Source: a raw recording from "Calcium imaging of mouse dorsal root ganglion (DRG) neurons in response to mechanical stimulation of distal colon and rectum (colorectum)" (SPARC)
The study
DRGs still connected to the colorectum are kept ex vivo in 32-34°C Krebs solution and imaged while the colorectum is distended, its mucosa sheared by fluid flow, or chemicals perfused, to characterize colorectal afferents and locate them across ganglia.

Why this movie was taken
One of many recordings, not chosen for what it shows. It films the L2 ganglion of mouse 20200609 (female, 19.7 weeks, zymosan group). The file name indicates mucosal shear; onset times are not recorded. VGLUT2 sensory neurons express GCaMP6f (brighter when calcium rises); only a small share of a ganglion's neurons serve the colon. Top: widefield fluorescence, reduced in size. Bottom: same field, aligned, each spot's rise over its baseline relative to its surroundings (black none, white 4%), lightly smoothed in space and time. It hides field-wide changes; focus shifts, movement or debris can light it up, and rings or crescents during tissue shifts are probably dust. There are 175 frames, 0-34.8 s, one in 12 of 2100 kept, so brief events can be missed. Scale not recorded; the record's pixel size and frame rate do not fit this file.

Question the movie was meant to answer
Do any neurons in this ganglion change calcium during colorectal mucosal shear, and if so which and when?

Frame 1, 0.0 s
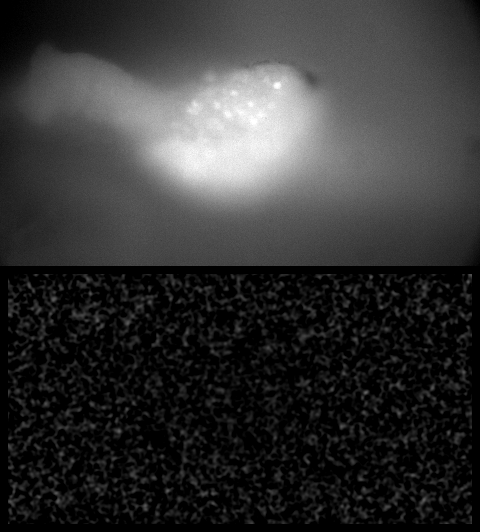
The L2 dorsal root ganglion houses cell bodies of sensory neurons, each with one axon branch running to the periphery and another to the spinal cord. Here the ganglion is the bright oval swelling, and the tapering trunk leaving one end is a root or nerve carrying those axons. Few of its neurons, if any, are likely to innervate the colorectum: in mice, tracing from the distal colon labels mainly L6, with far fewer cells in S1 and T13-L1 (PMC11263295), and the splanchnic supply is usually placed at T10-L1 (PMC12401814), so L2 lies at the edge. When flow shears the mucosa, mechanosensitive endings can depolarize and fire; spikes that reach the soma open voltage-gated calcium channels, and GCaMP6f in VGLUT2 neurons brightens. The soma therefore reports, at a distance, what the gut terminal sensed. Zymosan produces colorectal hypersensitivity in mice (PMC3477568), but one recording cannot test that.

At present the ganglion appears to be at baseline. A dozen or so somata stand out near the upper margin, one especially bright, yet none rises above its own baseline: the change map holds only fine noise, no stronger over the ganglion than outside it. Their brightness probably reflects indicator level, resting calcium or focal depth rather than firing. The hazy, brighter lower flank likely holds many neurons below focus, whose individual responses would be hard to resolve.

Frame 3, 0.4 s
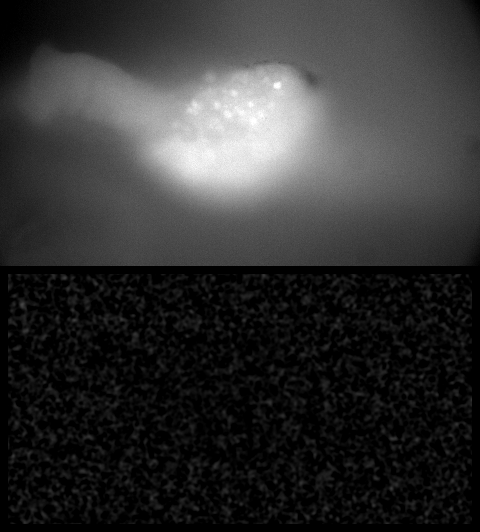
The ganglion's neurons stay at rest over these 0.4 s: the same somata near the upper margin, including the brightest, keep their relative brightness, and no cell-sized spot emerges in the change map over any of them. The faint texture there dims evenly inside and outside the ganglion, so it is most likely noise averaging down rather than falling calcium.

The steadiness supports reading the bright cells as differing in indicator level, resting calcium or depth. It is a weak test, though, because somatic GCaMP6f signals in other preparations often take a few hundred milliseconds or more to decay, so an already active cell would barely have changed yet. With shear onset unrecorded, this quiet could mean that flow has not begun, or that none of the resolvable neurons is responding to it.

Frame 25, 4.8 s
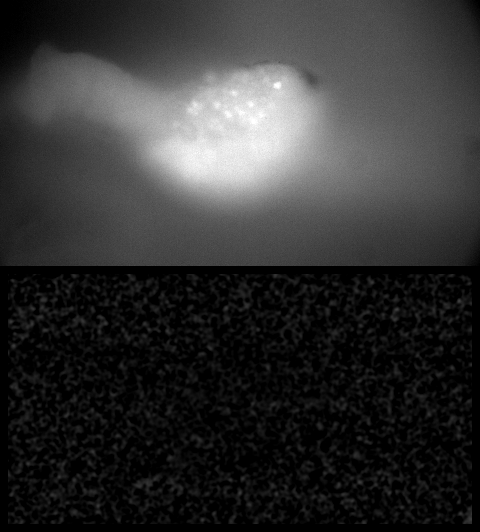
The ganglion's resolvable neurons remain at rest through 4.8 s. The somata near the upper margin keep their positions and relative brightness, and no cell-sized rise persists over any of them in the change map. Faint flecks come and go between frames, as often off the ganglion as on it, so they are noise rather than firing.

This is a stronger test than the first 0.4 s. A single GCaMP6f transient would normally have decayed substantially within about 4 s, so the brightest somata are unlikely to have been caught just after a burst. Steady indicator level, resting calcium or depth explains them better, although sustained firing at a constant rate could also hold a soma bright without registering as a change. Nor does the quiet exclude sparse spiking in colorectal afferents: one or two spikes may admit too little calcium to stand out against the out-of-focus glow. Whether shear has begun remains unknown.

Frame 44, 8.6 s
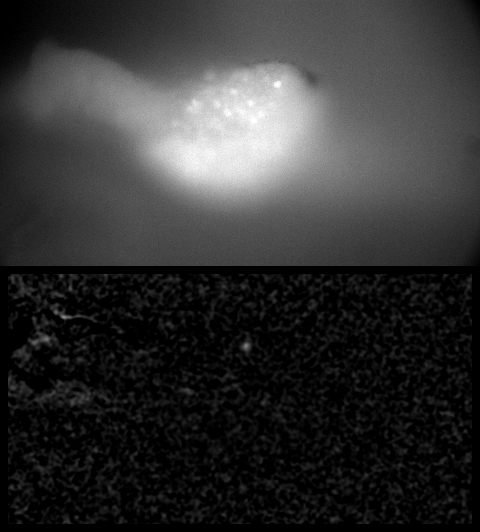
One neuron near the ganglion's upper margin has probably begun to fire. A compact, soma-sized spot is absent from the change map at 6.0 s, emerges at about 6.4 s, is already about two-thirds grown by 6.8 s, peaks at 7.8 s at roughly 2% over baseline and still holds about four-fifths of that at 8.6 s, while the brightest somata show no comparable rise. A climb spread over more than a second suggests several spikes adding calcium rather than one, although smoothing stretches it somewhat. This cell is not conspicuous in the raw image, consistent with resting brightness being a poor guide to activity. Single spikes in well-focused DRG somata usually give more than 3% (PMC6513768), so a signal this small is probably diluted by out-of-focus glow. A colorectal afferent answering shear would fit, but so would spontaneous firing, since stimulus onset is unknown.

The nerve or root trunk shifts from about 8.4 s, lighting its edges and lower flank in streaks. This is movement, not axonal calcium; flow or gut motion might be tugging it. The neuron's signal came about 2 s earlier, while the tissue was still, and does not jump when the shift arrives, so displacement is unlikely to explain it.

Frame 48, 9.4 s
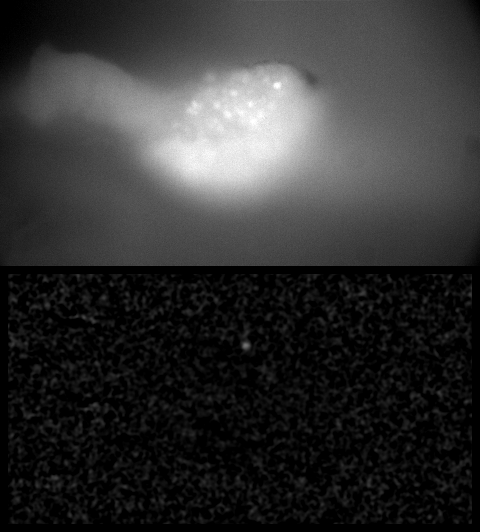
The neuron near the upper margin keeps its calcium raised, and its activity now separates clearly from the tissue movement. Its compact spot holds roughly steady from 8.6 to 9.4 s, while the streaks along the nerve or root trunk persist through 9.2 s and have almost gone by 9.4 s as the trunk settles back. A signal that began before the shift and outlasts it is hard to explain as displacement, so the case for real calcium entry is stronger.

The elevation has now lasted about 3 s and has lost only about a fifth of its peak. Since GCaMP6f in DRG somata usually returns to baseline within 1-2 s (PMC6513768), the cell is probably still firing, with calcium entry roughly balancing clearance, though slow somatic clearance remains possible. No other neuron joins it: a faint elongated patch at the trunk end of the ganglion disappears along with the streaks, so it was probably movement too. One sustained responder would suit a sparse colorectal afferent population, but does not show that shear drove it.

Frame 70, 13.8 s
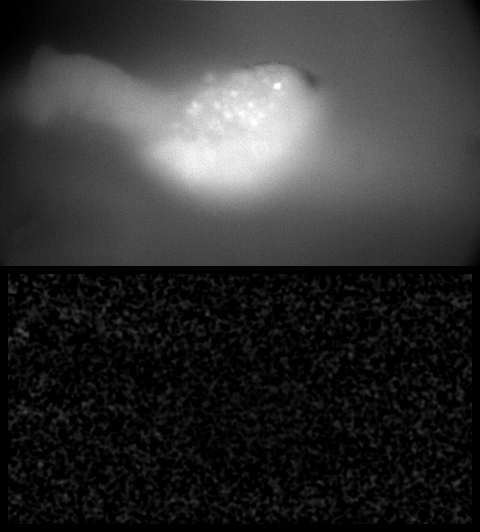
The first neuron's calcium falls and rises again, and a second soma joins it. The first cell's spot drops to less than half its plateau by 10.6 s, wavers at that level to 11.6 s, recovers to about 1.2% at 12.2 s, then declines and is close to the noise by 13.8 s. The second, among the brighter somata deeper in the ganglion, appears at 9.8 s, peaks at 10.2 s, dips by 11.4 s without returning to baseline, and peaks again almost equally at 12.0 s before fading after about 13.2 s.

A drop within about a second suggests reasonably fast clearance, so the earlier plateau more likely reflected continued firing than slow calcium removal. The return would then be a new burst. The second cell switches on while the first is declining, so they do not simply share one drive; their rebounds, however, peak within about 0.2 s of each other, which could mean afferents sharing a stimulus, such as pulsatile flow or gut movement, or coincidence.

The tissue shifts slightly near 10.6 and 13.0 s, but the second cell's onset and both rebounds come while it is close to rest, and the larger shift at 8.4-9.2 s left the first cell's signal unchanged. Displacement therefore explains these changes poorly. Most resolvable neurons remain quiet.

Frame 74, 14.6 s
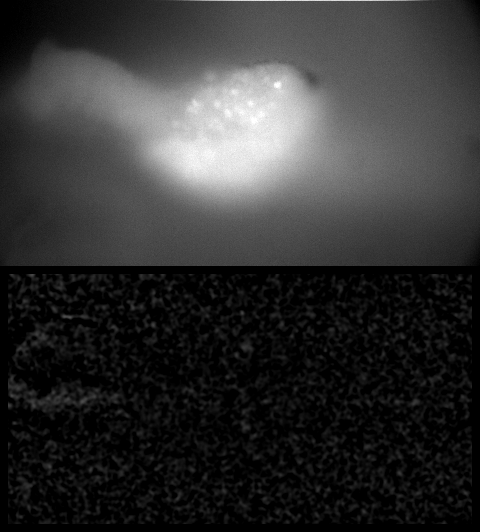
The first neuron near the upper margin probably starts another, smaller calcium rise. Its spot, close to the noise at 13.8 s, re-emerges by 14.2 s and persists through 14.6 s at roughly half the strength of its earlier plateau, clearly above the noise. A few new spikes in a cell that had nearly cleared its calcium would produce this. The second soma fades to baseline, and the brightest cells stay steady.

The nerve or root trunk shifts again at 14.6 s, lighting its edges; the faint edge at 14.4 s is probably the same shift spread by smoothing in time. The spot returns about 0.4 s earlier, while the tissue is still near rest, and does not jump when the shift arrives, so calcium explains it better than displacement, although a slow change of focus cannot be excluded. Pump pulsation or gut movement could be tugging the tissue; nothing here shows that it excites the cell.

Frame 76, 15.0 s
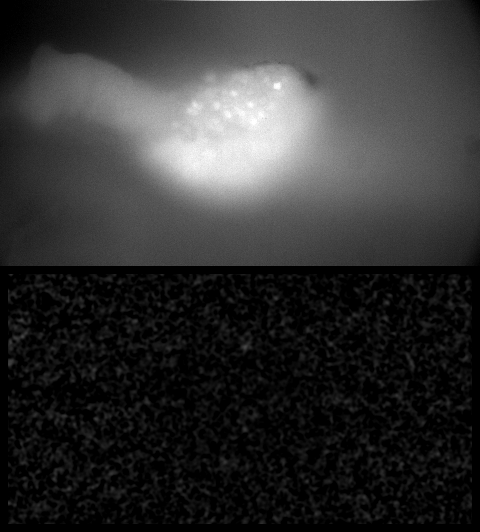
The neuron near the upper margin keeps a modestly raised calcium level while the tissue settles. Its soma-sized spot stays in place at 14.8 and 15.0 s at about the strength it had at 14.6 s, although the trunk's edge streaks have gone by 14.8 s, leaving only weak traces at its far end at 15.0 s. If the spot came only from the trunk's brief shift, it should have faded with the streaks, so its persistence further favors calcium.

The signal is still less than half the cell's earlier peak, and the ganglion could sit at a slightly different depth after the trunk returns. Smoothing in time also prolongs it a little. A small elevation lasting about 0.8 s fits low-rate firing or clearance after a few spikes. No other soma clearly joins, and nothing here links the activity to shear.

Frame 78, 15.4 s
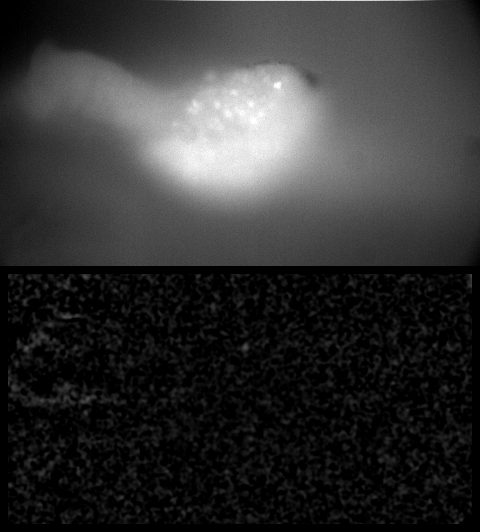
The neuron near the upper margin probably still holds its calcium raised while the nerve or root trunk is displaced again. Its soma-sized spot stays in place at 15.2 and 15.4 s with almost unchanged strength, a little more compact and above the noise, and no other soma clearly joins it. The trunk's edges light faintly at 15.2 s and distinctly at 15.4 s as its free end shifts slightly, so this is tissue movement rather than calcium in its axons.

The spot has now lasted about 1.2 s, through one shift, a settling and the start of another, without following the trunk's swings. That favors low-rate firing or slow clearance over displacement, although the ganglion moves less than the trunk. This shift comes only about 0.8 s after the last. Tugging by gut movement or flow could produce it, and its link to shear remains unknown.

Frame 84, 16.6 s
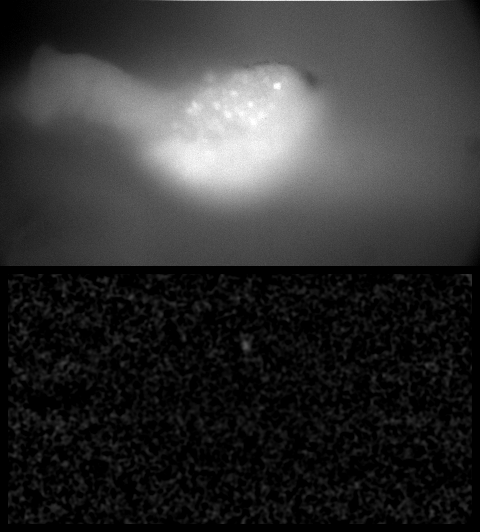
The neuron near the upper margin probably takes in more calcium, because its spot now stands out more clearly than at any time since it reappeared at 14.2 s. It stays in place from 15.4 to 16.2 s, perhaps dimming slightly at 16.2 s, then strengthens at 16.4 and 16.6 s to about two-thirds of its 7.8 s peak. A build-up over about 2.4 s suggests repeated spikes adding calcium faster than the soma clears it. No other soma convincingly joins.

The trunk settles by 15.6 s, shifts again at 16.0-16.2 s and settles by 16.4 s. The spot persists through both quiet phases and grows after the second, so displacement alone explains it less well, although a slow focus drift may contribute. Shifts at 14.6, 15.4 and 16.2 s are evenly spaced at about 0.8 s. Pump pulsation is a plausible guess, though sparse sampling could disguise the true rhythm. Whether shear drives this cell remains unknown.

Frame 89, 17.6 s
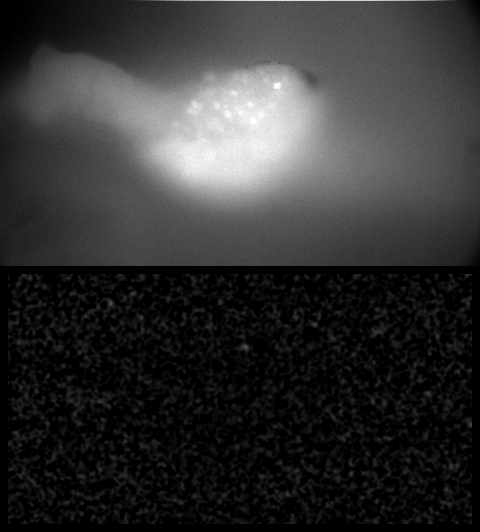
The neuron near the upper margin is probably clearing calcium after its latest build-up. Its spot is strongest at 16.6 s, then weakens and shrinks gradually to a little over half that by 17.6 s, still above the noise. A decline spread over most of a second fits a soma in which spiking has slowed while pumps and buffers bring calcium down, though the time smoothing stretches it somewhat.

The trunk makes only small swings as this happens, one near 17.0 s and a slight one the other way near 17.4 s. The spot therefore fades without a large shift, which favors calcium over displacement, although slow focus drift remains possible. The swing near 17.0 s falls where a 0.8 s beat would put it, only weaker than those before, so a regular tug such as pump pulsation remains plausible. No other soma joins, and the brightest cells stay steady, so activity in this interval is confined to one probable responder with no established link to shear.

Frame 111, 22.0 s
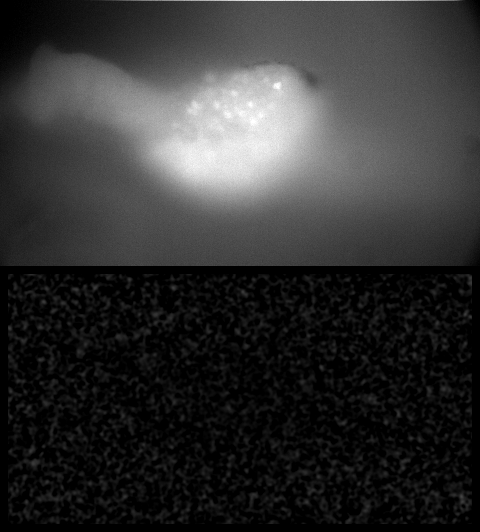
The neuron near the upper margin returns to resting calcium and stays there: its spot, still visible at 17.6 s, is lost in the noise by 18.4 s and does not return through 22.0 s. No other soma shows a rise, and the brightest cells keep their relative brightness. Spiking has probably stopped, or become too sparse to detect, while pumps and exchangers cleared the remaining calcium.

The nerve or root trunk goes on shifting, at 17.8, 19.4, 20.4 and 20.8 s, lighting its upper edge sharply at 19.4 s, yet the neuron's spot accompanies none of the shifts after 18.4 s. The largest are comparable to those at 14.6-16.2 s, so trunk displacement is not enough to produce the spot, which favors a calcium origin for the earlier rises, although slow focus drift remains possible. It also gives little support to the idea that tugging itself excites this cell. The silence could mean that shear ended, that the ending adapted, or that a spontaneous bout finished.

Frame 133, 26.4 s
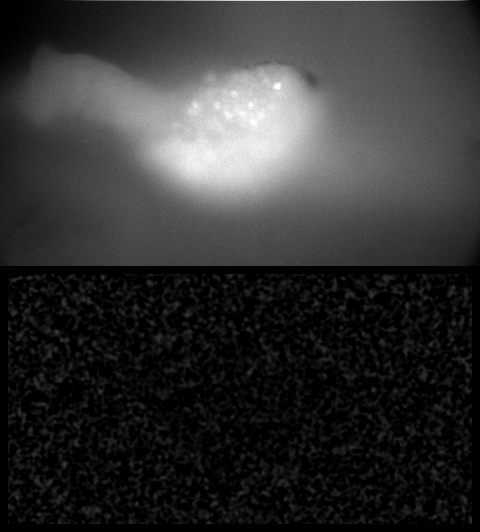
The neuron near the upper margin probably remains at resting calcium: no spot returns at its position from 22.0 to 26.4 s, and no other soma shows a lasting rise. Its silence has now lasted about 8 s, far longer than the pauses between its earlier rises, so the bout that ran from roughly 6.4 to 18.2 s looks finished rather than briefly interrupted. Sparse spikes or short transients between the kept frames could still be missed.

The nerve or root trunk still shifts several times, weakly at 22.2-22.6 s and more clearly at 24.6 and 25.4 s, when its upper edge lights distinctly before settling by 26.4 s. The neuron again shows no accompanying rise, adding to the case that trunk displacement alone does not create its signal. Something still tugs the tissue, but whether that is gut movement or flow cannot be told, so the quiet does not show that shear has stopped.

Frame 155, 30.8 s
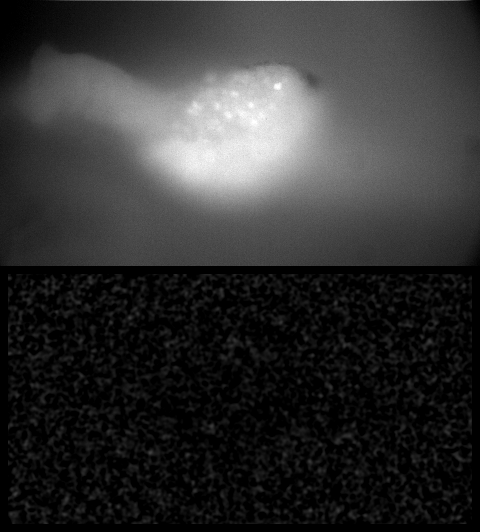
The ganglion stays at rest through 30.8 s: no soma-sized rise appears over the earlier responder or any other resolvable neuron since 26.4 s, and the brighter somata keep their relative brightness. The responder's silence now spans about 12 s, so its firing has probably stopped or become too sparse to detect, with calcium held near baseline.

The nerve or root trunk is also nearly still, with only a slow, slight drift near 27-28 s. Because the tissue hardly moves, this quiet cannot further separate calcium from displacement, unlike the silence during the shifts at 19.4, 20.8 and 24.6-25.4 s. The neuron's bout and the trunk's movement overlap poorly: the bout began at about 6.4 s, some 2 s before the first clear shift, and shifts went on for about 7 s after it ended. One stimulus driving both is therefore not supported, although flow could still excite an ending without visibly moving the tissue, and shear timing is unknown.

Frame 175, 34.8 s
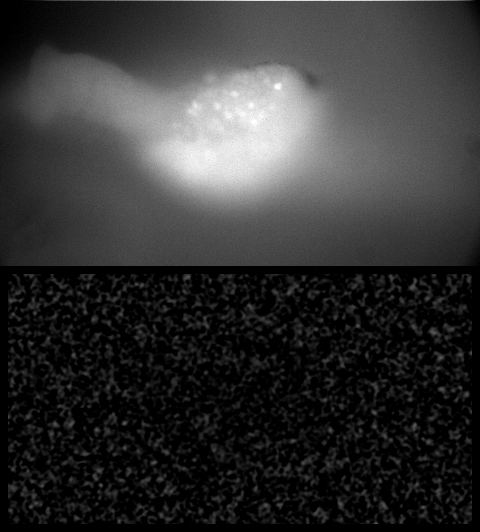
A different neuron, beside the earlier responder along the upper margin, probably takes in calcium briefly. Its spot lies about two soma widths from the first cell's, whose site stays at baseline throughout. It begins as a faint, diffuse glow near 31.2 s, becomes compact and peaks at about 1% at 32.2 s, and is fading by 32.8 s. The nerve or root trunk and the ganglion show no clear shift, so gross movement is an unlikely cause. A few spikes followed by clearance would fit, although a small focus change remains possible. The first responder's bout thus still looks finished, and this late activity belongs to another cell.

A second, shorter fleck appears among the brighter, deeper somata at about 33.2-33.6 s. It sits about half a soma width from the second responder's site, so it may be that cell or a neighbor, and so brief a signal does not establish firing. By 34.8 s these sites are quiet; the coarser grain across the whole field is probably a smoothing effect at the recording's end. None of these rises can be attributed to shear without its timing.

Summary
The L2 ganglion holds somata of sensory neurons, of which few are likely to innervate the colorectum. When an ending fires, spikes reaching the soma can open calcium channels and brighten GCaMP6f; pumps and exchangers then restore calcium.

Through about 6 s, no resolvable neuron left baseline. One soma near the upper margin then probably fired: its calcium signal emerged at about 6.4 s, peaked at 7.8 s at roughly 2%, held most of that to 9.4 s, fell to less than half by 10.6 s and rebounded at 12.2 s. After a low at 13.8 s, a smaller rise began at 14.2 s, strengthened to 16.6 s and was gone by 18.4 s; the cell then stayed quiet to the end. A second, deeper soma was raised from 9.8 to 13.2 s, with near-equal peaks at 10.2 and 12.0 s. A third, beside the first but distinct from it, rose briefly at 31.2-32.6 s.

The nerve or root trunk shifted repeatedly between 8.4 and 25.4 s. The first cell's signal began before any clear shift, did not step with the shifts, and was absent during comparable ones at 19.4, 20.8 and 24.6 s, so calcium is the likelier cause, though subtle focus changes remain possible.

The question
The movie answers partly. It supports one neuron changing calcium, from about 6.4 to 18.2 s, and probably a second, from 9.8 to 13.2 s; both rises exceed anything outside the ganglion and appear in the raw fluorescence as well as the change map. The third cell's rise at 32.2 s is also above the noise but small and single, so it is tentative, and a fleck at 33.4 s does not establish firing. The brightest somata showed no convincing rise, but sparse spiking, deep cells and events between kept frames could be missed.

Whether shear drove these cells is not answered: flow onset is unrecorded, no separate evidence identifies them as colorectal afferents, and spontaneous firing would look the same. Mouse tracing places distal colon afferents mainly in L6, with far fewer in S1 and T13-L1 (PMC11263295), so a colorectal origin in L2 should not be assumed. In another recording at the same focal plane, probably during distension, the first two sites stayed flat. That would fit mucosal afferents, which answer shear but not distension (PMC6513768), yet equally fits occasional spontaneous activity.

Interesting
First, the main responder alternated between elevated and lower calcium for about 12 s. GCaMP6f in DRG somata usually returns to baseline within 1-2 s (PMC6513768), so repeated spiking is likely. Irregular bursting, adaptation and recovery, or changing stimulation at its ending could explain it. I am fairly confident in the rises, but not in their cause. Repeated timed shear with no-flow controls, and fiber or soma recording, would test this.

Second, the responders were inconspicuous at rest, while the brightest somata showed no clear rises. Bright cells may carry more indicator or resting calcium, or lie nearer focus. I am fairly confident in the contrast, less so in its explanation. A focus series, a calcium-independent reference label and a depolarizing potassium challenge would help, the last showing whether the silent cells can still report calcium.

Third, the second cell switched on while the first was declining, yet both rebounded within about 0.2 s near 12 s. A shared stimulus reaching endings of different sensitivity could do this, as could chance. Confidence is low from one coincidence. Analyzing all 2100 frames alongside pump timing and gut motion, over repeated trials, would show whether the pairing recurs.

